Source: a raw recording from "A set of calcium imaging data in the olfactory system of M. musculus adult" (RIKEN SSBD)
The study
The authors use in vivo two-photon GCaMP imaging in adult mice to record sensory neurons, their axon terminals in glomeruli, and mitral/tufted cells, comparing activity during different nasal airflows and odor dilutions.

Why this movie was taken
It is one of many recordings in that comparison, not chosen for what it shows, and may be uneventful. It shows the olfactory bulb of a living mouse, inferred to be mitral/tufted cell dendrites in glomeruli, with valeraldehyde 1:1000 under continuous airflow instead of sniff pulses (odor and airflow inferred from the file label). A periodic-airflow recording accompanies it. Both panels show the same 509 x 24 µm strip, 0.66 µm per displayed pixel. Top: GCaMP fluorescence (gray, brighter when calcium rises). Bottom: dF/F against the mean of 41-46 s; black no change, red +30%, yellow +80%, white +150% or more, blue -25%, cyan -50%. Frames are 0.106 s apart, each the mean of 3 scans, from 41.0 to 60.8 s of a 315 s recording. Stimulus times are not recorded; the first of six odor presentations is inferred, from sampled trials of the series, at about 48 s. There is no motion or bleaching correction, and the detector offset was not subtracted.

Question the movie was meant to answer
Does fluorescence in this strip change around the odor presentation under continuous airflow, and if so where, when and in which direction?

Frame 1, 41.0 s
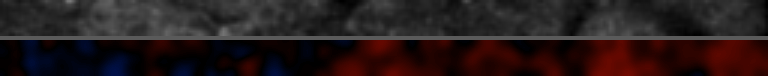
The strip crosses a row of olfactory bulb glomeruli, probably seen through the GCaMP-filled apical dendrites of mitral and tufted cells, which would make the rounded, mottled patches dendritic tufts and the darker gaps between them periglomerular cells, unlabelled tissue or vessels. In the bulb generally, each glomerulus collects axons from sensory neurons sharing one odorant receptor. Their glutamate depolarizes the tufts, and calcium enters through voltage-gated channels and NMDA receptors, while periglomerular and granule cells inhibit the same output neurons. A glomerulus can therefore brighten with excitation or dim when inhibition suppresses ongoing firing. Sensory neurons also respond to airflow [PMC13116878], so sniff pulses normally pace this circuit; continuous flow removes that rhythm, and the test is how valeraldehyde then changes the output.

About 7 s before the inferred odor, the dendrites carry low, uneven resting calcium. Several neighboring glomeruli in one half of the strip sit slightly above their own 41–46 s mean, by roughly 5 to 10% and up to about 15% in patches, while the other half is near its mean. That is probably spontaneous activity shared across glomeruli, though small tissue movement or a slow drift could contribute; one frame cannot separate these, and none of it can yet be attributed to odor.

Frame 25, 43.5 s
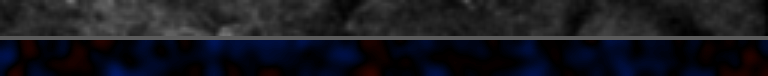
The glomeruli are still at rest, and their calcium wavers around baseline without settling into a response. The elevation shared by one half of the strip was brief: its outermost glomeruli fell slightly below their mean within about 0.4 s, and the rest followed by 41.8 s. That argues against the slow drift I suggested earlier.

The brightest dendritic tuft region, in the other half, rises twice, by about 6% on average at 42.6–42.7 s and again by about 7% at 43.2–43.4 s, with patches reaching 13 to 17%. Between these rises it returns to its mean, and by 43.5 s most of the strip is at or slightly below its mean. One glomerulus beyond a dark gap instead dips by about 8% at 43.2 s, while the brightest tufts are high.

Bursts of spontaneous mitral/tufted firing, driven by background sensory input and curtailed by local inhibition, could produce such subsecond swings. Small shifts in depth from breathing or heartbeat, or noise in this dim signal, could too. The glomerular outlines stay in place, which does not exclude depth movement. Because these swings precede the inferred odor, an odor response would have to be larger, longer or consistently localized to stand out.

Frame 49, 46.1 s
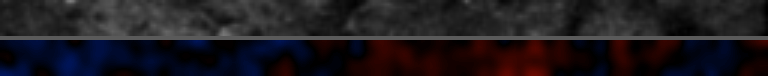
The glomeruli are still fluctuating around rest, with no sustained response before the inferred odor onset. The brightest tufts dip by about 5% near 44.4 s, rise by about 3% along with the middle glomeruli at 45.2 s, and are slightly below their mean again by 46.1 s. The middle glomeruli, between two dark gaps, swing from about 4% below their mean at 45.7 s to about 5% above it at 46.1 s, with patches near +13%, while the brightest tufts stay low.

These reversals follow glomerular borders: neighboring stretches of tuft within a group rise and fall together, whereas tissue on opposite sides of a dark gap varies almost independently. They therefore look less like noise alone and more like signals shared within a glomerulus. Sister mitral and tufted cells, which share sensory input and are coupled within their tuft, could produce them by firing together, with local inhibition ending each burst. They lack the regular 0.6 s rhythm that the accompanying periodic-airflow recording shows before odor, as expected if sniff pulses pace that rhythm. Depth movement from breathing remains a rival explanation, since tissue pulsation can also affect neighboring glomeruli unequally. The rise at 46.1 s is no larger than earlier swings, so it cannot be called an odor response.

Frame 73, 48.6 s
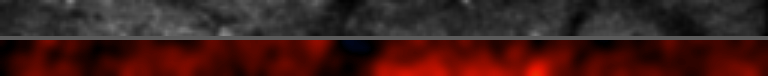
The mitral and tufted dendrites probably begin to respond to valeraldehyde at the end of this interval. Until 48.5 s the glomeruli only fluctuate: the half with the brightest tufts rises by about 5% at 46.9 s and falls as far below its mean by 47.4 s, and from 48.2 to 48.5 s the middle glomeruli sit about 5 to 7% low. By 48.6 s calcium is up in nearly every glomerulus, roughly 7 to 10% in most and 14% in the middle group, where patches reach 25 to 35%, while the dark gap beside that group stays near baseline.

This rise is broader than any earlier swing and close to the inferred onset. Valeraldehyde evokes patterned responses in the output neurons of the dorsal bulb [PMC3610170], so sensory axons probably release glutamate onto several sets of tufts at once, most strongly in the middle ones. A depth shift or arousal-linked input could also lift the whole strip, and the flat gap is weak evidence against this because the unsubtracted offset mutes changes in dim tissue. Persistence will be the test.

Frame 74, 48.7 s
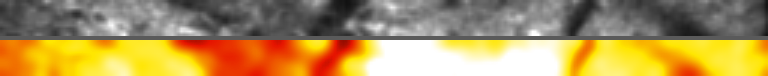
The mitral and tufted dendrites are now strongly excited together, very probably in response to valeraldehyde. Within one 0.1 s frame, calcium in the middle glomeruli jumps from about +14% to around +150%, the top of the scale, and flanking glomeruli reach roughly +65 to 90%. A neighboring stretch rises only to about +40%, as though its receptors bind the odor less well or local inhibition restrains it more.

So steep a rise suggests that sensory axons arrive nearly synchronously and drive bursts of spikes in the tufts, with NMDA receptors and voltage-gated channels admitting calcium. Excitation among sister cells probably amplifies it. The modest rise at 48.6 s was therefore probably its leading edge.

The same glomeruli jump in the same frame of the accompanying periodic-airflow recording, so the trigger is probably a timed stimulus rather than a spontaneous burst. The inferred onset comes from signals like this one, however, so the timing alone cannot prove that odor, rather than a change of airflow at delivery, is the cause. The dark gaps stay in place while the tissue around them nearly doubles in signal or more, which makes a depth shift an unlikely main cause. The gaps' own smaller rise may be light from adjacent tufts. No glomerulus is suppressed.

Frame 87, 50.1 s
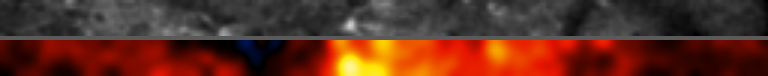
The mitral and tufted dendrites respond to the odor as two peaks within about a second, then lose most of their calcium rapidly. By 49.0–49.1 s the response has spread: the middle glomeruli are beyond the top of the scale, several flanking glomeruli reach about +140%, and the weak stretch reaches +95%. At 49.3 s calcium falls by more than a third of its rise in most flanks, to about +90 to 100% in those that had reached +140%. The middle group dips by a similar share in raw fluorescence, although the clipped scale hides much of this. By 49.6 s both are back near their first peak, whereas the weak stretch regains only about +70%.

The circuit therefore does not simply hold a steady plateau without sniff pulses. Recruited inhibition or a brief lapse in sensory drive could cut the burst in two, and weaker recovery in one stretch would fit local adaptation. The peaks are 0.5 to 0.6 s apart, close to the artificial sniff period, and the periodic-airflow recording has peaks at the same times, so a pulse in odor or air delivery could also cause them.

Calcium then drops across the strip between 49.7 and 50.1 s. Most flanking glomeruli return to about +10 to 15%, while the middle group keeps about +30 to 70%, with a compact bright process beside the dark gap higher still, near +105%. Stronger or longer input there, or slower calcium clearance, could explain the remainder. So synchronous a fall suggests withdrawn drive or strong shared inhibition; unrecorded odor timing prevents a choice. The weak stretch is back at its mean, so suppression is not established.

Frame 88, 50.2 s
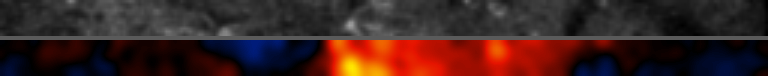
The mitral and tufted dendrites keep losing odor-period calcium, and the response is now confined largely to the middle glomeruli and the gap tissue at their edge. In 0.1 s the middle glomeruli slip to roughly +15 to 45%, and the compact bright process at their edge falls from about +105% to about +70%. The flanking glomeruli are back near their means.

The weak stretch next to the middle group sinks slightly, by about 4% on average and 10% at its lowest. Periglomerular or short-axon cells, driven by the strongly active neighbors, could be holding its output below resting firing, or its cells could be hyperpolarized after their own burst. However, dips this deep also occurred before the odor, so suppression still needs to persist to be believed.

Excited tissue and tissue at or below rest meet within about 20 µm. That shows how local the remaining calcium is, but a strip-wide change added to it would leave the same border. The middle glomeruli probably retain some input or firing, or are still clearing a larger calcium load through pumps and exchangers, with GCaMP's own decay slowing the fall.

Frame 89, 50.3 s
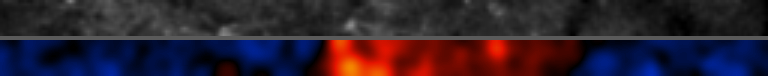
The mitral and tufted dendrites lose still more calcium, and the fall now involves the whole strip. In 0.1 s much of the middle group drops from about +25% to roughly +15%, while its compact bright process falls to about +50%. The flanking glomeruli on both sides slip to about −5 to −10%, joining the weak stretch.

Dips on both sides weaken the idea that only the weak stretch was held down by its active neighbors. Broad inhibition could follow the burst, with periglomerular and short-axon cells acting in the glomeruli and granule cells on the mitral/tufted lateral dendrites; fading sensory drive would add to it. The middle group still retains the most calcium.

Suppression remains unproven, because the dips match pre-odor ones and a strip-wide light or depth change could add to them.

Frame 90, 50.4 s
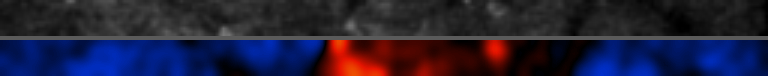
The mitral and tufted dendrites outside the middle glomeruli sink further below rest, while the middle group nears baseline. In 0.1 s both flanks go from about −5 to −9% to roughly −12%, with the lowest patches near −20%. This is the third successive frame of decline and deeper than the pre-odor dips, in which no glomerulus fell more than about 8% on average, so post-excitatory suppression gains some support. Probably periglomerular and granule cells recruited by the burst are silencing background firing, aided by the output neurons' own afterhyperpolarization. A few tenths of a second is still short, and a small depth or light-level change remains possible.

Within the middle group, calcium in most of the tuft tissue slips to about 0 to +25%, but the compact process at one edge keeps about +35 to 40% and another compact structure near the far side about +30%. A separate patch inside the dark gap, about 15 µm from the process, also stays near +30 to 40%. These may be thicker dendrites or cell bodies, whose smaller surface-to-volume ratio would slow calcium clearance.

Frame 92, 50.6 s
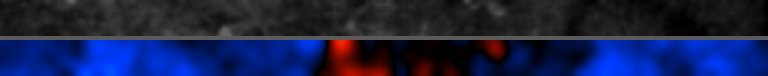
The mitral and tufted dendrites outside the middle glomeruli fall further below rest, to about −19% across the brightest tufts and the far flank, and to −25 to −28% in the strongest patches. These dips exceed the pre-odor ones and have kept deepening for about 0.4 s, so post-excitatory suppression is now better supported. Granule and periglomerular cells recruited by the burst probably silence background firing, letting pumps and exchangers take dendritic calcium below its resting level. A slow depth or light-level change remains possible, because much of the strip falls together.

Most of the middle group has returned to baseline, with small areas slightly below it, so its excitation is nearly over. The compact process is fading too, to about +15%, close to the structure near the far side. The strongest remainder, about +25 to 35%, is now the separate patch inside the dark gap. That patch may be a cell body lying between glomeruli, where calcium clears more slowly than in fine tufts, or it may keep some input of its own; its dim resting signal also makes a small change look large.

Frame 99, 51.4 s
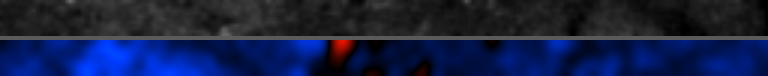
The two flanks now part ways: dendrites on the compact-process side stay suppressed, while those beyond the far side of the middle group recover. The first stays near −18 to −21% across its brightest tufts, with the strongest patch at −25 to −30%, throughout these 0.8 s. The far flank bottoms out near −20% on average and −30% at its lowest around 50.8–50.9 s, then climbs from 51.2 s to about −9%.

Dips this long outlast the pre-odor swings, and their unequal timing weakens a uniform light or depth change. In the periodic-airflow recording the same flanks also fall below rest at this point, and their sniff-paced swings nearly vanish, so the dip belongs to the stimulus sequence and is unlikely to be chance movement. Post-excitatory inhibition therefore looks more likely, probably released sooner in some glomeruli because their granule and periglomerular partners, or returning background input, differ. A pause or change of airflow after the odor, or tissue movement locked to the stimulus, could produce the same timing.

Most middle glomeruli slip to about −5 to −10%, so their excitation has ended too, and the compact process has fallen to its mean or just below. Only the patch inside the dark gap stays raised, at about +20 to 30%, consistent with slow calcium clearance or continued firing in one structure between the glomeruli.

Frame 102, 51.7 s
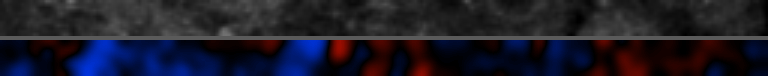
The mitral and tufted dendrites are coming out of their post-odor dip, again unevenly. The far flank crosses its resting mean first: patches appear above it at 51.6 s, and by 51.7 s much of that flank sits at about 0 to +10%. The compact-process flank follows, with its outer end and parts of its interior back near the mean. Its strongest patch eases from about −25% to −15 to −20%, and the inner stretch beside the dark gap stays near −12%, with its lowest part near −20%.

Fading granule and periglomerular inhibition, with background input returning, would let calcium re-enter this way. The two persistent patches suggest that inhibition or afterhyperpolarization lasts longer in some tufts. However, much of the strip rises together, so shared input or a small depth shift could add to the recovery.

Small parts of the middle group reach about +10%, the compact process stays at its mean, and the patch inside the dark gap holds near +15 to 20%. The new rises are no larger than pre-odor swings, so they do not by themselves indicate a second odor response.

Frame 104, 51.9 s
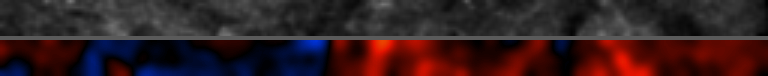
The mitral and tufted dendrites of the middle glomeruli and far flank now rise above rest instead of merely recovering. In 0.2 s both areas climb to about +10 to 25%, with one tuft region in the middle group near +40% and a band in the far flank near +30%. The compact process joins them at about +10%, and the patch inside the dark gap has faded to a similar level.

The compact-process flank lags: its outer end is slightly above its mean, but its brightest tufts average about −3% and the inner stretch about −8%. That sharp divide, with the gap between the rising areas still flat, argues against a uniform light change, though uneven tissue movement could contribute.

Rebound firing as inhibition lifts, or renewed sensory drive, probably causes the rise. Averaged over the middle group and over the far flank it already exceeds any pre-odor swing, so a second odor-related wave is now plausible; persistence will decide.

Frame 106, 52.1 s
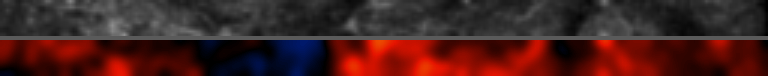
The mitral and tufted dendrites carry the rise into the lagging flank, so calcium is now above rest along most of the strip. In 0.2 s the outer half of the compact-process flank climbs from about −3 to +4% to roughly +10%, with its brightest tufts near +30%. Much of the middle group reaches +20 to 30%, and its +40% patch persists as similar patches form nearby. The compact process, which had returned to rest, is excited anew and climbs from about +10 to +30%. The far flank has levelled off near +10 to 20%, its band fading slightly.

This staggered sequence looks more like local release from inhibition, or renewed input reaching glomeruli at different strengths, than one strip-wide light change; uneven tissue movement remains possible. The rise is now broader than the pre-odor swings but far weaker than the odor burst, so rebound firing seems likelier than a second burst.

Only the inner stretch beside the dark gap stays at about −5 to −10%. Its dip has lasted nearly 2 s, so inhibition probably lingers there, though low fluorescence makes its depth uncertain.

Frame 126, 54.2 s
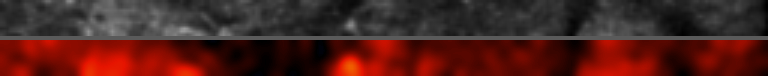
The middle glomeruli sustain their second rise for nearly 2 s instead of letting it fade, so renewed or lingering sensory drive now looks likelier than the brief rebound I favored. Much of their dendritic tissue holds at about +20 to 40% through 53.9 s, then slips to roughly +10 to 20% by 54.2 s. The far flank shares the rise, holding near +20% in its brighter glomerulus, so the second wave is not confined to the middle group.

The compact process is re-excited most, climbing from about +30% at 52.1 s to nearly +80% at its center by 52.7–52.9 s, peaking again near 53.8 s, and still near +45% at 54.2 s. Slow clearance cannot produce such rises; fresh calcium entry through renewed firing or synaptic input probably does, although a small depth shift could exaggerate it in so compact a structure.

The inner stretch beside the gap is back at its mean by 52.4 s and stays slightly above it, so its inhibition has lifted. The outer half of that flank fluctuates between about +5 and +20%, and is high as the middle group weakens at 54.2 s. Those opposite changes argue against a shared light change. Its level stays mostly above the pre-odor swings, so it probably carries a weaker share of the second wave with spontaneous activity on top.

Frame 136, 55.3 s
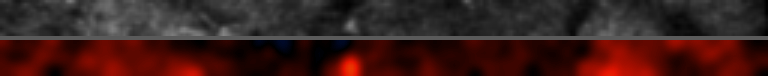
The middle glomeruli are letting their second rise fade, about 3 s after it began. Their dendrites briefly regain about +15 to 20% at 54.4–54.8 s, then sink to roughly +5 to 10% by 55.3 s. The compact process follows the same course, peaking near +60% at its center around 54.6 s and falling to about +40%. That shared timing suggests that it and the adjacent tufts receive common drive, probably lingering sensory input that is now weakening, while its higher calcium may reflect stronger firing or slower clearance.

The brightest tufts of the flank lose about half of their +20% rise between 54.4 and 54.6 s, then regain it by 54.9 s, which supports spontaneous activity there. The far flank fades to about +10% by 55.1 s, then rises to nearly +20% in its brighter glomerulus at 55.3 s while the middle group stays low. Separate inputs and local inhibition probably now govern these groups, though uneven tissue movement could contribute. The inner stretch stays near or slightly above baseline, so its suppression has not returned.

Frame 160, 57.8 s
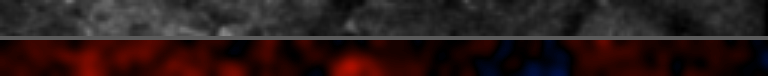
The mitral and tufted dendrites are settling into weak, fluctuating activity, and the second wave is essentially over in the middle glomeruli. Most middle-group tufts swing between baseline and about +10% before ending near their mean, with patches in the part nearest the far flank about 5% below it, no deeper than pre-odor dips. The flanks remain slightly raised. The far flank reaches about +25% at 55.4 s, loses most of this by 55.7 s, regains +20% at 55.9 s, then fades to about +5%. The brightest tufts reach about +20% at 55.9–56.1 s and drop within half a second to about +8%.

The middle group does not follow these swings, as expected if separate inputs and local inhibition govern the groups again. Uneven tissue movement could contribute.

The compact process declines from about +40% to +20%, as expected if its drive is waning. It sinks to less than +10% at 57.0–57.3 s and recovers to about +25% by 57.6 s; its outline fades too during the dip, so a brief focus shift may contribute.

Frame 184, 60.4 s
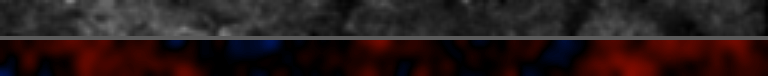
The mitral and tufted dendrites return to resting fluctuation, and the middle glomeruli lose the last trace of their odor-related calcium. The compact process falls to its mean by 58.1 s, recovers only to about +15% at 58.3 s, then is near its mean from 58.7 s onward. That probably marks the end of residual firing or synaptic drive, though the process also looks fainter, so a small focus shift may contribute. The middle tufts and the inner stretch beside them dip by about 2 to 5% around 59.5–60.0 s, with patches near −10%, and largely recover by 60.4 s, matching pre-odor swings rather than renewed suppression.

The brightest tufts rise by about 11% at 58.3 s, lose it within 0.4 s and repeat it at 58.8 s. The far flank stays mostly about 5% above its mean, with rises to about +10% at 59.1 and 60.4 s. Background input with local inhibition probably drives both independently, but slow tissue drift could support the far flank's elevation. Neither resembles the earlier near-synchronous odor burst.

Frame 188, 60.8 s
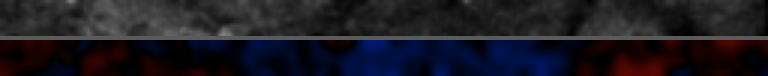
The middle mitral and tufted dendrites slip below rest again as the excerpt ends. From slightly above their mean at 60.4 s, they fall progressively to about 5% below it by 60.8 s, with patches near −10%, and the inner stretch joins late. The brightest tufts stay near +6% until 60.6–60.7 s, then fade toward baseline, while the far flank loses most of its rise by 60.5 s and partly regains it. Waning background input or local inhibition probably lowers the middle group's output, though a small depth change could contribute. The dip resembles pre-odor swings, so it does not show renewed odor-evoked suppression.

Over the excerpt, these glomeruli responded under continuous airflow near the inferred odor time: a broad burst of about one second with two peaks, strongest in the middle group, then a dip mainly in the flanks and a weaker second rise in the middle group and flanks. The burst is the secure part. The later phases clearly exceed the pre-odor swings, but their cause remains tentative with one presentation and no recorded stimulus times.

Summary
In the olfactory bulb, sensory axons excite mitral and tufted dendrites within glomeruli, while periglomerular and granule cells restrain them. Here GCaMP reports calcium in what are probably those dendrites. From 41.0 to 48.5 s, calcium wavered around rest in subsecond swings of at most about 10% per glomerulus, shared within glomerular groups but not across the dark gaps. It rose modestly at 48.6 s, then jumped at 48.7 s across the strip. The burst had two peaks, at 49.0–49.1 and 49.6 s, parted by a dip of more than a third of the rise in most of the strip at 49.3 s. The middle glomeruli exceeded +150%, probably because valeraldehyde drove their sensory input most strongly. Most of this calcium was lost by 50.1 s. The flanks then fell to about −20% (−30% in patches) around 50.6–51.2 s, possibly through inhibition recruited by the burst, and recovered unevenly from 51.2 s. A weaker second rise began near 51.9 s. It reached about +20 to 40% and lasted about 3 s in the middle group, with smaller, more variable rises in the flanks, suggesting lingering or renewed drive. By 58–60.8 s, activity again resembled the pre-odor fluctuations.

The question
Largely answered for this presentation. Fluorescence clearly increases near the inferred odor time: it begins at 48.6 s, steepens at 48.7 s and stays high, with a partial dip at 49.3 s, until 49.7 s. The increase involves nearly every glomerulus and is strongest in the middle group, which still retains calcium at 50.1–50.4 s. The direction then reverses in the flanks (50.3–51.7 s, clearest at 50.6–51.2 s), and a weaker rise follows at 51.9–55 s. All three phases exceed the pre-odor swings. The accompanying periodic-airflow recording of the same strip shows the burst, the dip and the later rise at nearly the same times, so the sequence is probably tied to the stimulus. There the pre-odor signal and the later rise are broken into 0.6 s swings, whereas here they are not; that is what continuous airflow appears to change. The link to valeraldehyde is still inferred, because stimulus times were not recorded and there is no odor-free control. A change of airflow at delivery or stimulus-locked movement could contribute to the later dip and rise.

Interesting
1. The flanks dip while the middle glomeruli retain calcium (50.3–50.6 s), and in the periodic recording the sniff-paced swings nearly vanish during the same dip. This could be lateral inhibition or afterhyperpolarization following the flanks' own burst, or an interruption of airflow after the odor. Confidence is high for the signal and low for its cause. Record nasal pressure, repeat presentations with a calcium-insensitive reference fluorophore, then silence periglomerular or granule cells.

2. A second rise starts about 51.9 s without a comparable burst, strongest in the middle group but shared by the flanks. In the periodic recording the sniff-paced swings return then, larger than before the odor. Residual odor, heightened responses to airflow or rebound firing could cause this. The rise itself is well supported; its cause is not. Record odor concentration with a photoionization detector, image sensory terminals alongside the output dendrites, and check all six presentations.

3. Two small structures at the middle group's edge behave differently. The compact process returns to rest by about 51.2 s, then climbs to nearly +80% at 52.7–52.9 s, so slow clearance alone cannot explain it; it may be a thick dendrite or tufted cell receiving stronger renewed drive. A separate patch inside the dark gap about 15 µm away stays raised by 15 to 30% through the dip and may be a cell body clearing calcium slowly. Confidence is moderate for the signals and low for identity. Take a z-stack, label single cells sparsely, and pair imaging with electrophysiology.

